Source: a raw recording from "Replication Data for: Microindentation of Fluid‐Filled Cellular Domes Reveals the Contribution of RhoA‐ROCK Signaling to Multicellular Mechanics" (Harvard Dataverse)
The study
Cultured cell monolayers form fluid-filled domes, places where the sheet lifts off the dish. The authors indent domes with a micro-tensiometer to study RhoA-ROCK signalling in multicellular mechanics. Cell type and species are not stated; a lab sheet suggests iPSC-derived choroid-plexus-like epithelium (inferred).

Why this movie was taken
It belongs to a permeability assay with 4 kDa dextran. The same nine fields were recorded twice at '0hr' and twice at '2hr' of Rho activator (Rho Activator II, inferred; dose unknown), with no untreated time-matched control. This is field 7, last of four recordings, begun 183 min after the first baseline began, with higher detector gain and possibly changed focus. Grey is 488 nm-excited fluorescence, inferred to be dextran; darker areas then have less dye in the optical section. There is no recorded cell label, domes are not annotated, and the bright specks are unidentified. Top view, one confocal plane, 4x/0.2 NA, 3.04 µm/pixel, field 3.1 mm wide, binned 2x2; 15 frames, 86 s apart, 0 to 1198 s. Times of dextran and drug addition are unrecorded; no stimulus is recorded during filming. Contrast is fixed within the movie, with the brightest specks clipped; brightness cannot be compared between movies.

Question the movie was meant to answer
Does the distribution of dextran fluorescence in and around the domes change over 20 min at nominal 2 h of Rho activator, and where?

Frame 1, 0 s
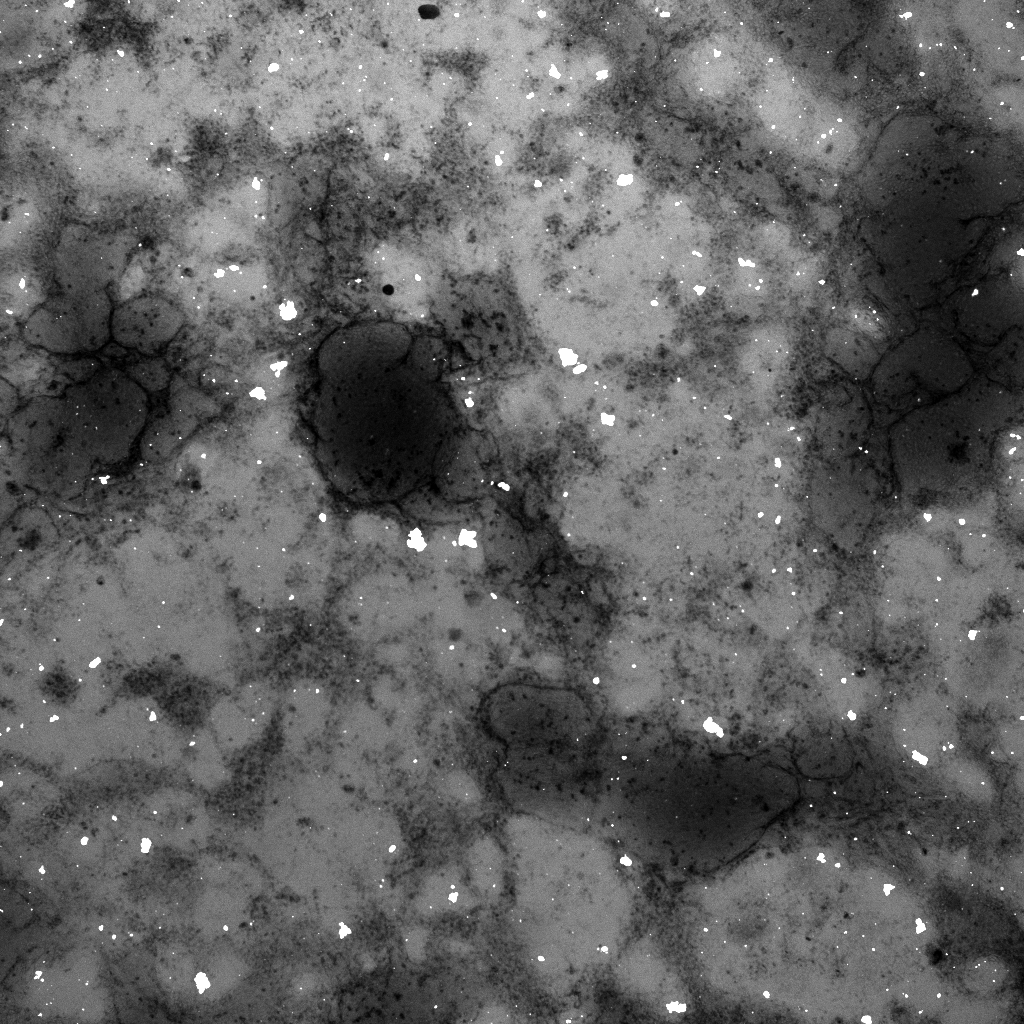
The system is a cultured epithelial sheet, possibly choroid-plexus-like, that lifts off the dish in places to form fluid-filled domes. In dome-forming epithelia generally, cells pump ions toward their basal side, water follows, and fluid trapped beneath the sheet inflates it, provided that tight junctions limit back-leak and the cells hold tension. Rho activators of this class generally keep RhoA active, so ROCK raises myosin contractility; this can stiffen the sheet or pull on its junctions. The 4 kDa dextran, a small tracer, tests whether that opens a route between the cells.

At nominal 2 h of activator, several probable domes still hold less dye than their surroundings: a rounded one about 400–550 µm across left of centre, and lobed groups near both sides and in the lower half. Thin, darker lines bound and subdivide them, probably folded or steeply inclined cell layers that displace dye. The mottled sheet between them probably consists of flatter cells with dye-filled medium in the section.

The contrast suggests that dextran has not equilibrated into these compartments. However, their interiors are not black, and one low-NA plane cannot separate dye inside from dye above or below. Dome height or shading by tissue could also contribute, so leakage cannot yet be judged.

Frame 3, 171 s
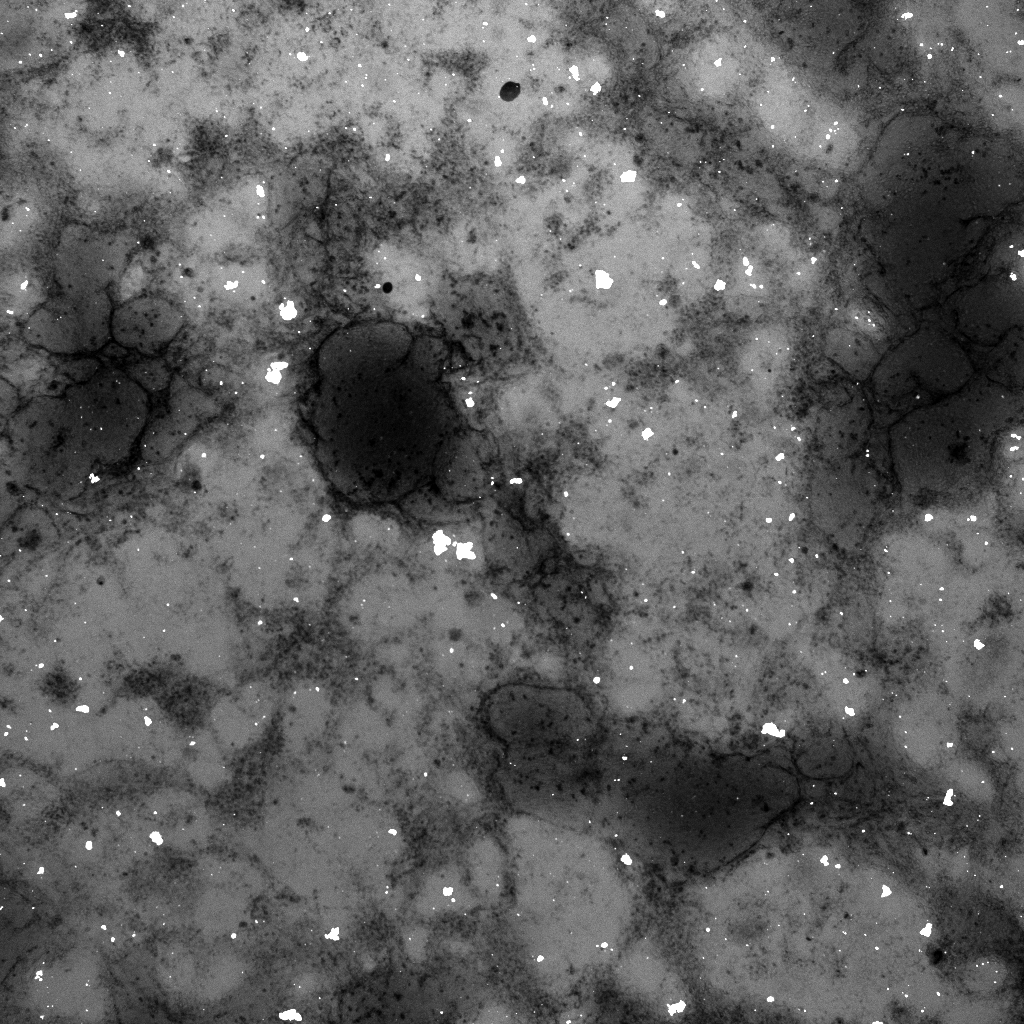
The epithelium holds its architecture for these three minutes: the probable domes keep their outlines, internal folds and lower dye signal, with no dextran front crossing a boundary and no swelling or collapse. In water, 4 kDa dextran diffuses at roughly 100–150 µm²/s, so an unobstructed compartment this wide would largely even out within minutes. The persistent contrast therefore fits a sheet that still restricts the tracer, although slow leakage, or steady shading by thick tissue, would look the same over this time.

What moves is loose material, probably in the fluid over the cells. Many bright aggregates shift tens to nearly 200 µm in differing directions while others stay put, perhaps adhering to the sheet. A dark, dye-excluding body travels about 60 µm, then nearly 300 µm in the next interval. Uneven fluid flow probably carries them. Convection is enough to explain this; cilia are possible in choroid plexus cells, but none are resolved here.

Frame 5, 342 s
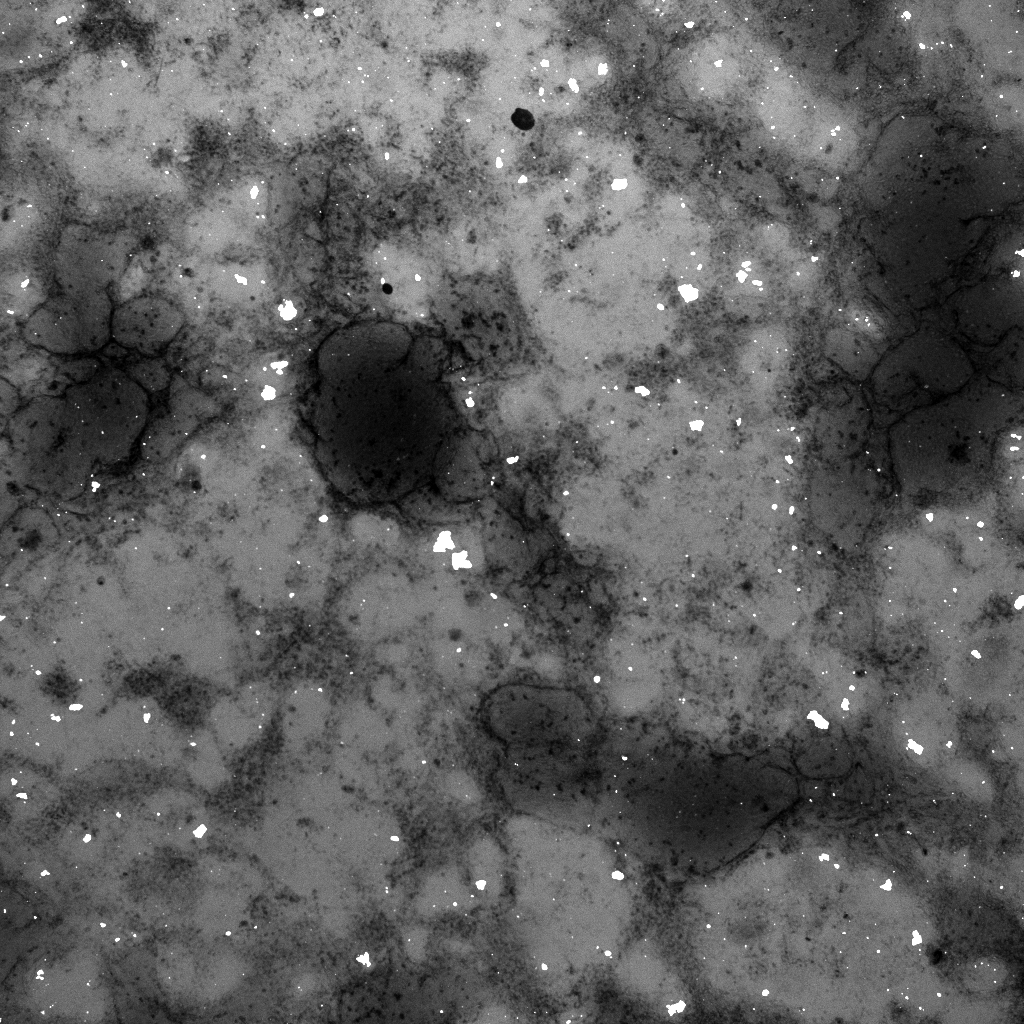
The epithelium keeps its domes through almost six minutes, but the main dome of the lower group is slowly gaining dye signal. It shows about 26% of the flat sheet's signal at the start, 27% at 171 s and 28% now, although the sheet itself has dimmed by about 2%. No advancing front is visible, which would fit 4 kDa dextran seeping across a tight but imperfect sheet, far more slowly than free diffusion would fill a space this size. A slight sinking of the dome, bringing more medium into the optical section, could look similar. The rounded dome keeps its rim, folds and darkest core, with no rupture or shrinkage, so fluid pressure and cell tension still appear balanced there. If RhoA-driven contractility is raised, it produces no visible reshaping.

The fluid above continues to move unevenly. The dark, dye-excluding body travels about 160 µm, then partly reverses by about 80 µm, while a large aggregate in the flatter region moves about 80 µm and then roughly 230 µm another way. A smaller dark body beside the rounded dome stays in place, and a pair of aggregates below it turns almost on the spot, as if loosely tethered. Such reversals argue against a single steady current or coordinated cell migration; weak, changing convection is more likely, though its source is unknown.

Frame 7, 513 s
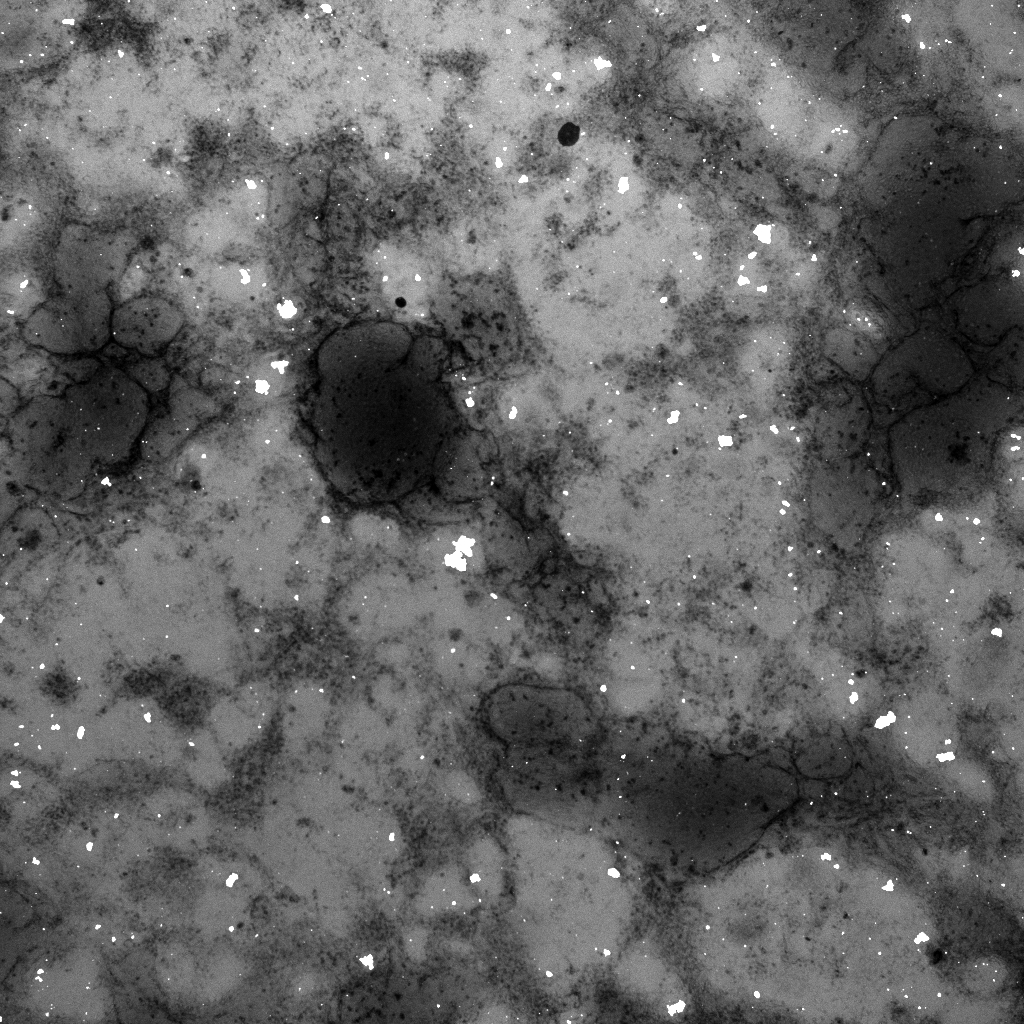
The epithelium still sustains its domes after about 8.5 minutes, while the main lower dome goes on gaining dye signal, now about 30% of the flat sheet's against 26% at the start. The lobe beside it gains too, from about 37% to 40%. Its partitions stay put and no front crosses it, so a large, open leak remains unlikely; slow entry of dextran through the sheet or its junctions is now the more natural reading, with slight settling of the dome as the alternative. The rounded dome keeps its folds and darkest core, and its small rise cannot be told from the brightening of the whole field. Neither pressure, tension nor RhoA activity is measured.

Loose material also rearranges, probably in the fluid over the cells. The large dye-excluding body moves about 150 µm, then 60 µm in another direction. A large aggregate over the flatter sheet travels about 180 µm, then 140 µm, while two others nearby head a different way, so local flow differs over a few hundred micrometres. The small dark body beside the rounded dome now moves about 50 µm, mostly in the second interval, so it is not firmly attached. The paired aggregates below the dome turn again.

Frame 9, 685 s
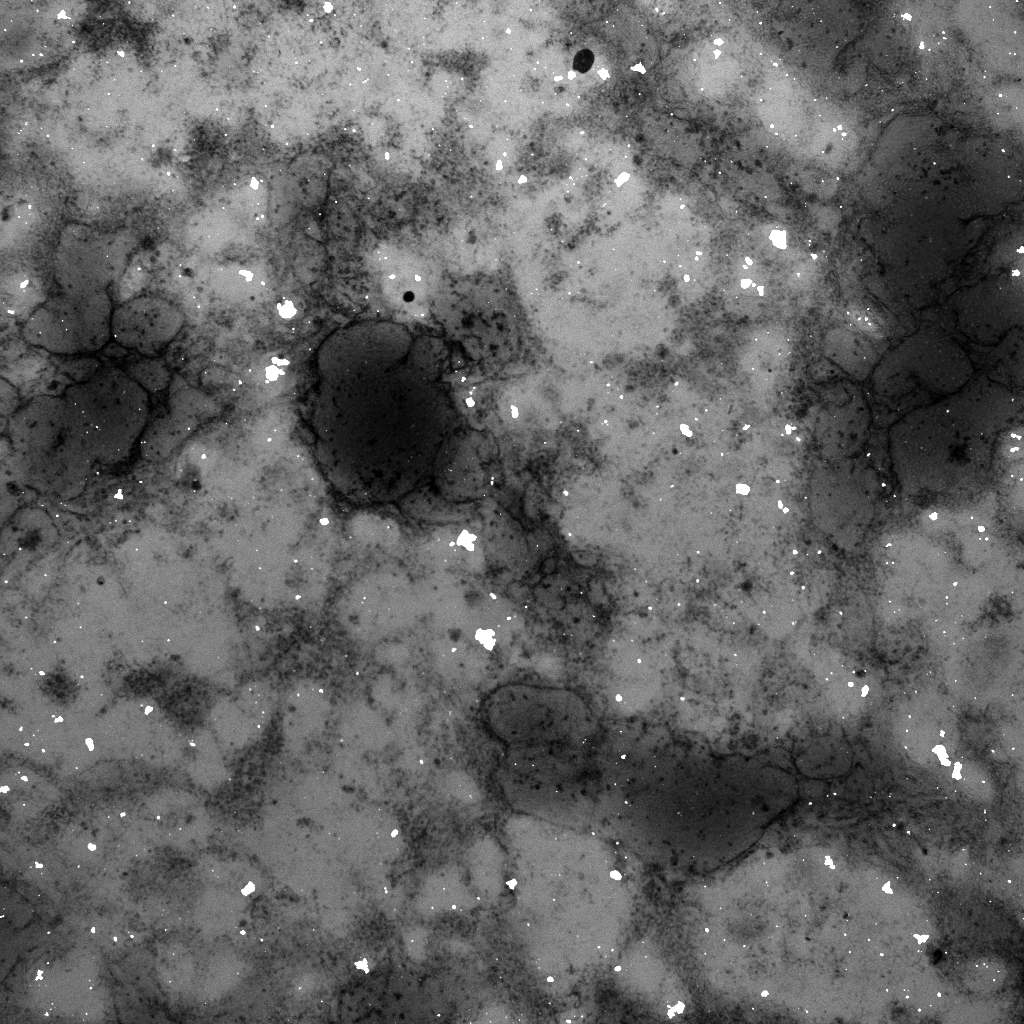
The epithelium still supports its domes after more than 11 minutes, and dextran remains lower within their outlines, but the main lower dome keeps filling in signal, to about 31% of the flat sheet's level. The rise is gradual and has no edge sweeping across the dome, as expected when tracer crosses the wall much more slowly than it mixes inside. The rounded dome and lower group keep the same partitions, with no new fold or collapse, so the sheet still restricts the tracer strongly and probably holds fluid pressure against cell tension. Slight settling of the lower dome could contribute.

In the loose material, the paired aggregates below the rounded dome come apart: one stays nearly in place, while the other moves about 85 µm and then about 180 µm, leaving them some 300 µm apart. Any loose tether therefore applies, at most, to the one that stayed. Elsewhere, a drifting aggregate beside the dome meets a fixed one, and the large dye-excluding body travels about 200 µm, then only about 30 µm. Uneven fluid flow and weak adhesion probably explain this.

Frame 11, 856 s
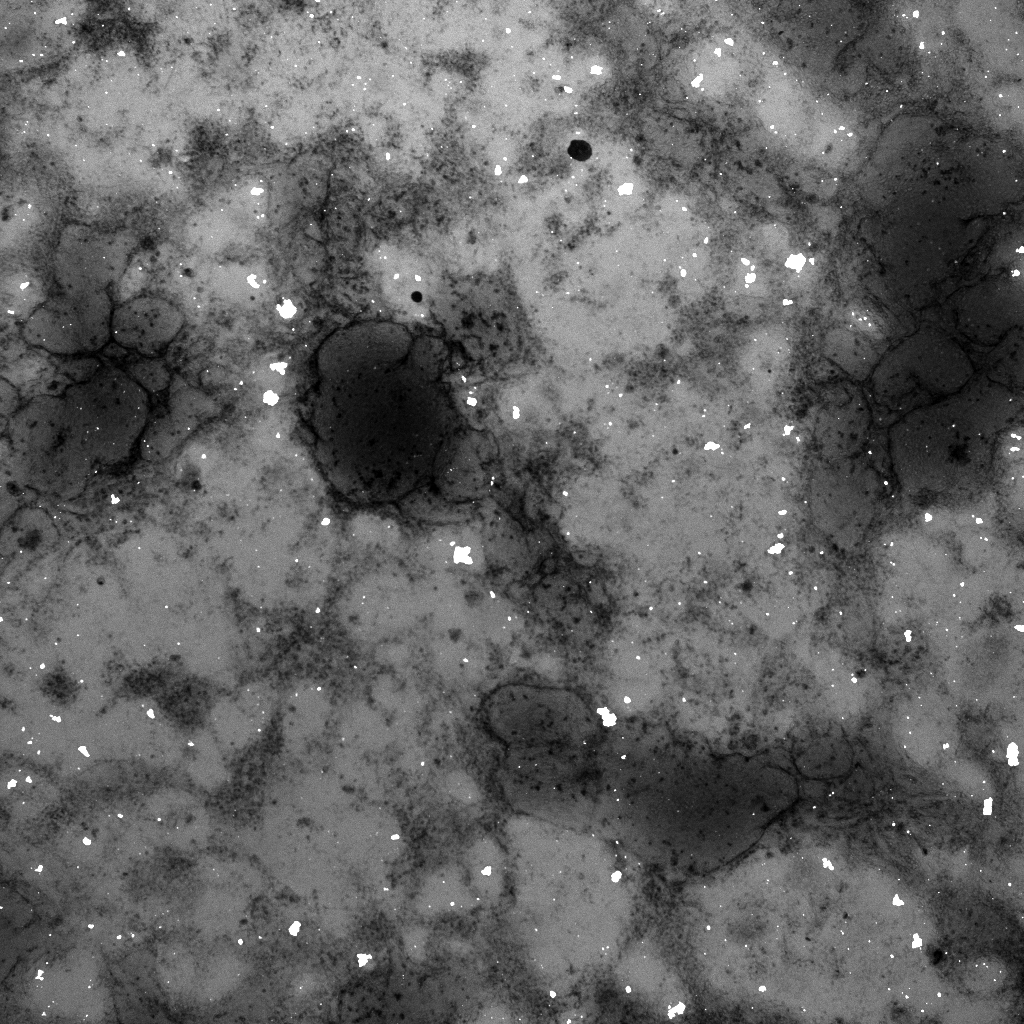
The epithelium still maintains its domes after more than 14 minutes, and the main lower dome continues its steady gain in dye signal, now about 32% of the flat sheet's and roughly a quarter above its starting value on that scale. The upper part of the lobed group on the far side from the rounded dome also creeps up, from about 23% to 26%, though there a field-wide brightening explains much of it. The rims, folds and partitions stay where they were. This argues against a large open leak but favours slow entry of dextran that differs from dome to dome, unless the lower dome is settling slightly.

The loose material shows how weak its contacts are. The two aggregates beside the rounded dome stay together at first, then lie about 95 µm apart, so their meeting did not bind them firmly. The large aggregate that left its partner travels about 200 µm, then 240 µm, to the edge of the lower lobed group, whose outline does not change. Its former partner also creeps about 20 µm in each interval, so it is not firmly tethered. The large dye-excluding body moves about 150 µm, then 125 µm. Uneven flow, probably in the fluid above the cells, explains this without cell movement.

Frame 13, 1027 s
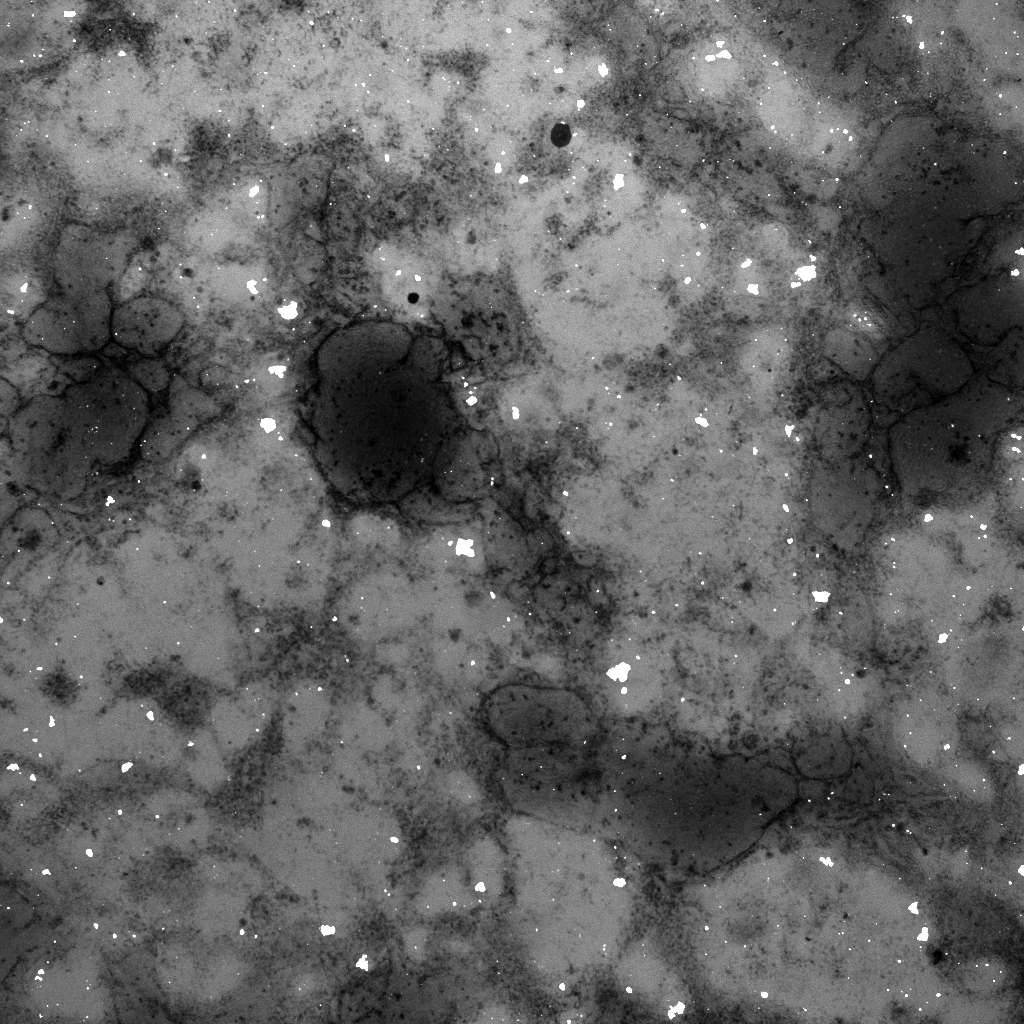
The epithelium still holds its domes after about 17 minutes, with dextran signal lower within their outlines, but the difference keeps shrinking in the main lower dome, which reaches about 33% of the flat sheet's signal. The climb has been close to constant in rate, with no jump that would mark a junction or wall giving way, so a slow, continuing seep of tracer is more likely than a sudden leak. The rounded dome and lobed groups keep their rims, folds and partitions, without deflation, so fluid pressure and cell tension probably remain near balance. Gradual settling of the lower dome could still mimic part of the rise.

The lower dome group does not capture the large aggregate that reached its edge. The aggregate stays within about 30 µm for one interval, then moves some 160 µm away over the flatter sheet, while the rim keeps its shape. It was perhaps briefly lodged, or in slower fluid. Meanwhile another aggregate travels about 100 µm, then 130 µm, and the large dye-excluding body moves about 40 µm before reversing by roughly 100 µm. Beside the rounded dome, two aggregates separate further, to about 165 µm. Weak contact and uneven fluid flow probably explain this, without cell migration.

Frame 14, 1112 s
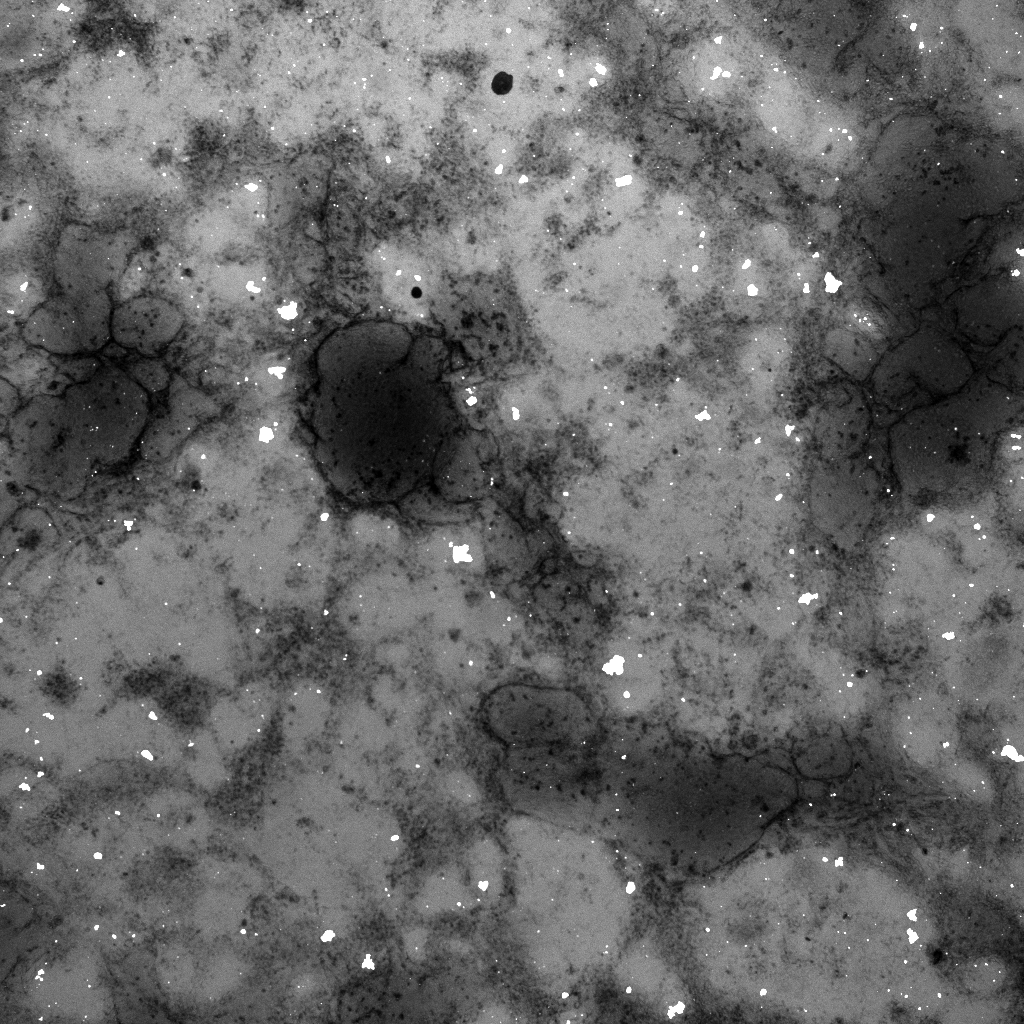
The epithelium continues to hold its domes after about 18.5 minutes, and the main lower dome edges up again to about 34% of the flat sheet's dye signal. Dextran is therefore probably still entering it, slowly, rather than having come to a steady level. The rounded dome and lobed groups keep the same rims, folds and partitions, and several aggregates along the rounded dome's flanks stay in place with them. The sheet around that dome shows no visible contraction or sliding, though ROCK-driven tension could be raised without shortening if the cells' attachments and dome pressure resist it.

The loose material keeps moving unevenly. The large dye-excluding body travels about 240 µm, keeping the general heading it took when it reversed, while the small dark body beside the rounded dome shifts only about 20 µm. An aggregate near the lobed dome group opposite moves about 80 µm toward it, and the separating aggregates beside the rounded dome now lie about 190 µm apart. Local fluid flow, with some particles stuck to the cells, probably explains this.

